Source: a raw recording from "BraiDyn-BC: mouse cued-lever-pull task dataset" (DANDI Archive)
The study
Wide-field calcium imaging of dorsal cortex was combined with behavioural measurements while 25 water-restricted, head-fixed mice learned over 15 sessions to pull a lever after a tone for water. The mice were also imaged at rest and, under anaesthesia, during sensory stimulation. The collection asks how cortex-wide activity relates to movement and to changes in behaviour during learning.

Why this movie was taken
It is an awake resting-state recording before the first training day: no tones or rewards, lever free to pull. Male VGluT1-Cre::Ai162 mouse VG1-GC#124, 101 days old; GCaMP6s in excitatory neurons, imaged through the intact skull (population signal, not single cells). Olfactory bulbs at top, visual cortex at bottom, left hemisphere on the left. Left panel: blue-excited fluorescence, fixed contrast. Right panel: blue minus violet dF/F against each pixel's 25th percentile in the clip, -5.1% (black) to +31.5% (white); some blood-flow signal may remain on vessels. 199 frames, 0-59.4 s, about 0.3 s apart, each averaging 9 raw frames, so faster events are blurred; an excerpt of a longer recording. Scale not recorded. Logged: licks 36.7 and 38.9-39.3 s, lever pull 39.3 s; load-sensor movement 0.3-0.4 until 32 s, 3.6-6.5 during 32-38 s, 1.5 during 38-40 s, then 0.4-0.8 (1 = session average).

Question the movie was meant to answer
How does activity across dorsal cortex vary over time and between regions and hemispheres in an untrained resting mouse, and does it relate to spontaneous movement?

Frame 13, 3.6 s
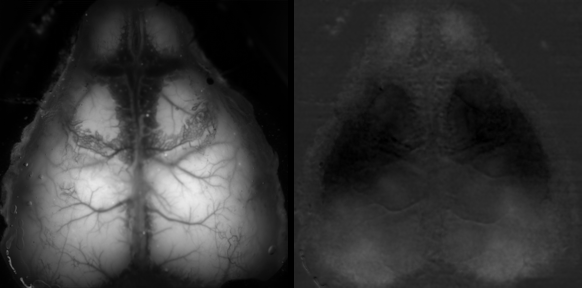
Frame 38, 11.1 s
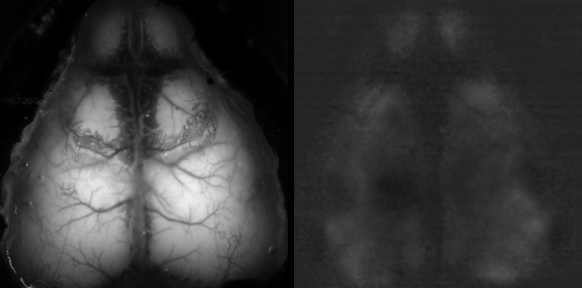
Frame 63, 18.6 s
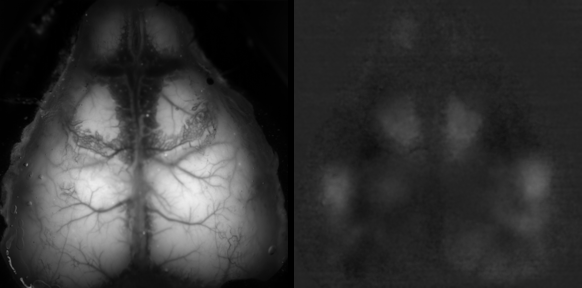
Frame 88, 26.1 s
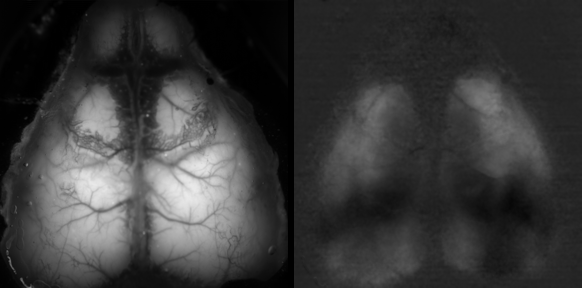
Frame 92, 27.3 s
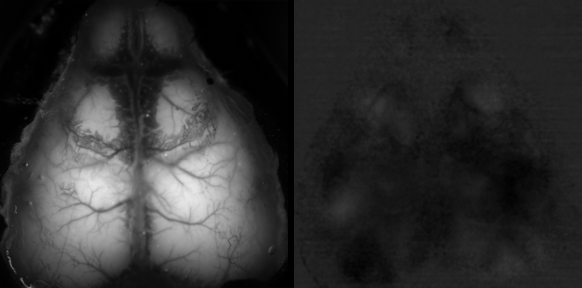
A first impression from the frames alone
Anterolateral silence seems to come in two kinds: one with bulb brightening and vessel-edge shift, one without. Seen: at 3.6-4.8, 21.9 and 32.1-32.4 s the anterolateral network drops to the display floor while medial frontal cortex is spared, the bulbs brighten (faintly at 21.9 s) and the same pial veins gain fine edge lines. At 25.2 and 27.3 s the network is also silent, but there are no clear vessel lines or bulb rise, and posterior cortex is quiet too. The notes treat these troughs mostly as one phenomenon. Inference: the first kind may be a covert arousal, sniffing or postural event that actively suppresses this network, with 32 s being the one that grew into logged movement. The second kind may be a passive loss of shared drive, as in quiet wakefulness. If so, the 3.6 s event would be an aborted version of the 32 s event.

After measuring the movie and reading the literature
Vessel shifts during frontal silences: probably alignment errors
In this one-minute clip the tiny blood-vessel shifts that seemed to mark a special kind of frontal brain silence are most likely made by image-alignment software reacting to brightness changes, and only 2 of the 8 deepest silences came with a clear olfactory-bulb brightening, so two kinds of silence are not shown.

The tests that would settle the cause (uncorrected frames, raw violet light, face, pupil or breathing records) could not be run, so mechanism here is inferred.

In this resting mouse the anterolateral sensorimotor network fluctuates strongly for 30 s with no logged movement. Its troughs are genuine: they appear in blue fluorescence on both sides. The question is whether they form two biological kinds, one marked by bulb brightening and vessel displacement.

The vessel marker fails as independent evidence. The image shifts front-to-back in steps of about 0.11 pixel, and also in reverse at anterolateral peaks. The dataset paper estimated displacement from the calcium images themselves. Registering a motionless brain whose brightness alone changes predicts the measured shift at r=0.91 here and 0.57-0.89 in five other movies, with the right direction on 192 of 192 displaced frames; a true shift would leak in slightly and with the opposite sign. Troughs without vessel lines are those in which posterior cortex dims too. Amplitude is less well predicted: 143 of 192 displaced frames reach 0.05 pixel, most misses lie outside this movie, 60 predicted frames showed no such shift, and side-to-side shifts are unexplained. I did not run the authors' software.

The bulb marker is weak. Only 2 of 8 deep troughs, 3.9 and 32.1 s, have a clear bulb rise; 21.9 s does not differ from 25.2 s. At 3.9 s an inferred, nearly uniform 4% fall in violet inflates the subtracted bulb signal about twofold and makes medial frontal cortex look spared. An equal blue bulb rise at 9.3 s has no trough, and 17.1 s has vessel lines without bulb. Evidence the other way: bulb change tracked trough depth over 12 early troughs (rho -0.66, uncorrected p=0.02) and the group test is borderline (p=0.066), both including those two events. Bulb rise at deep troughs is above chance in 0 of 5 other movies, with original or refitted masks, though only two are resting sessions.

What remains is one convincing event: around 31.5-32.4 s the bulbs and posterior cortex rise while anterolateral cortex falls, just before or at logged movement. This resembles published arousal effects and the pupil-like bulb, retrosplenial and visual traces of the dataset paper. Two neural kinds, or an aborted event at 3.6 s, are not excluded, but rest on too few events to cluster.

The practical lesson is that sub-pixel vessel edges in the six files examined follow the balance of activity and should not be read as movement without raw frames. That calcium brightness can bias registration is already recognised in two-photon work.

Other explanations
A. Real postural or sniffing displacement. For: logged movement at 32-38 s; real motion could covary with arousal; imperfect amplitude match. Against: stepped shifts (plateau SD 0.005 px over 115 frames), opposite steps at AL peaks, load sensor flat at 0.3-0.4 until 32 s, side-to-side displacement within 0.001 px at 3.3-5.0 and 21.6-22.5 s versus SD 0.01 px in true movement. About 0.07.
B. Two neural classes independent of vessel lines (active suppression vs loss of shared drive). For: posterior cortex up at 3.6, 17.1, 21.9 and 32.1 s, down at 25.2 s. Against: bulb and posterior levels uncorrelated over 12 troughs (rho 0.18, p=0.57), 17.1 s dissociates, one clear member of the second class. Formal clustering not run: too few events. About 0.1.
C. 3.6 s is an aborted 32 s event. For: AL down, bulb and visual up, also in blue. Against: bulb inflated by the violet dip, equal bulb rise at 9.3 s without a trough, no behavioural evidence. About 0.1.
D. The 3.9 s violet dip is haemodynamic or movement-related, not lamp. Uniformity over bulbs and cortex and about 1 s duration argue for lamp, but violet was only inferred as blue minus (B-V). About 0.2.

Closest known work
Nearest for the artefact: PMC9142688 (opened, passages; PatchWarp) says changing calcium brightness can affect the correlation between template and target images and normalises local intensity for it. Same cause; differs in being two-photon, cell-level. Left as new: only the demonstration that sub-pixel shifts in these wide-field files follow antero-posterior activity balance (a technical case of a known problem).
Nearest for the biology: PMC12307678 (opened, passages), bulb, retrosplenial, auditory and visual traces share a pupil-like time course in the task; no troughs. PMC5883328 (opened, passages; Shimaoka 2018), arousal depolarises then hyperpolarises V1 and auditory cortex but only hyperpolarises barrel cortex; same direction, but voltage imaging, running mice, no bulb. Searches 16-19, 23, 24 found no two-kind trough report.

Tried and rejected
Display clipping as source of troughs: rejected, present in blue. Vessel shift as an error of my estimator: rejected by injection and brightness-only controls. Circularity of the brightness prediction: rejected, true shifts leak 0.01 px with opposite sign, and results hold after undoing shifts and with broader smoothing. Regional deformation: shift similar in three bands. Poor mask placement in other mice: refitted masks change p for rec_16130853 from 0.48 to 0.16 but none is significant. Processing of the clip: 9-frame averaging explains intermediate shift values and could hide brief sniffs or twitches; the 25th-percentile baseline includes the 32-40 s event but a static baseline cannot create steps; B-V subtraction contributed to the 3.9 s bulb rise; the 60 s excerpt leaves few troughs. First registration model failed on a library argument, rerun as a check.

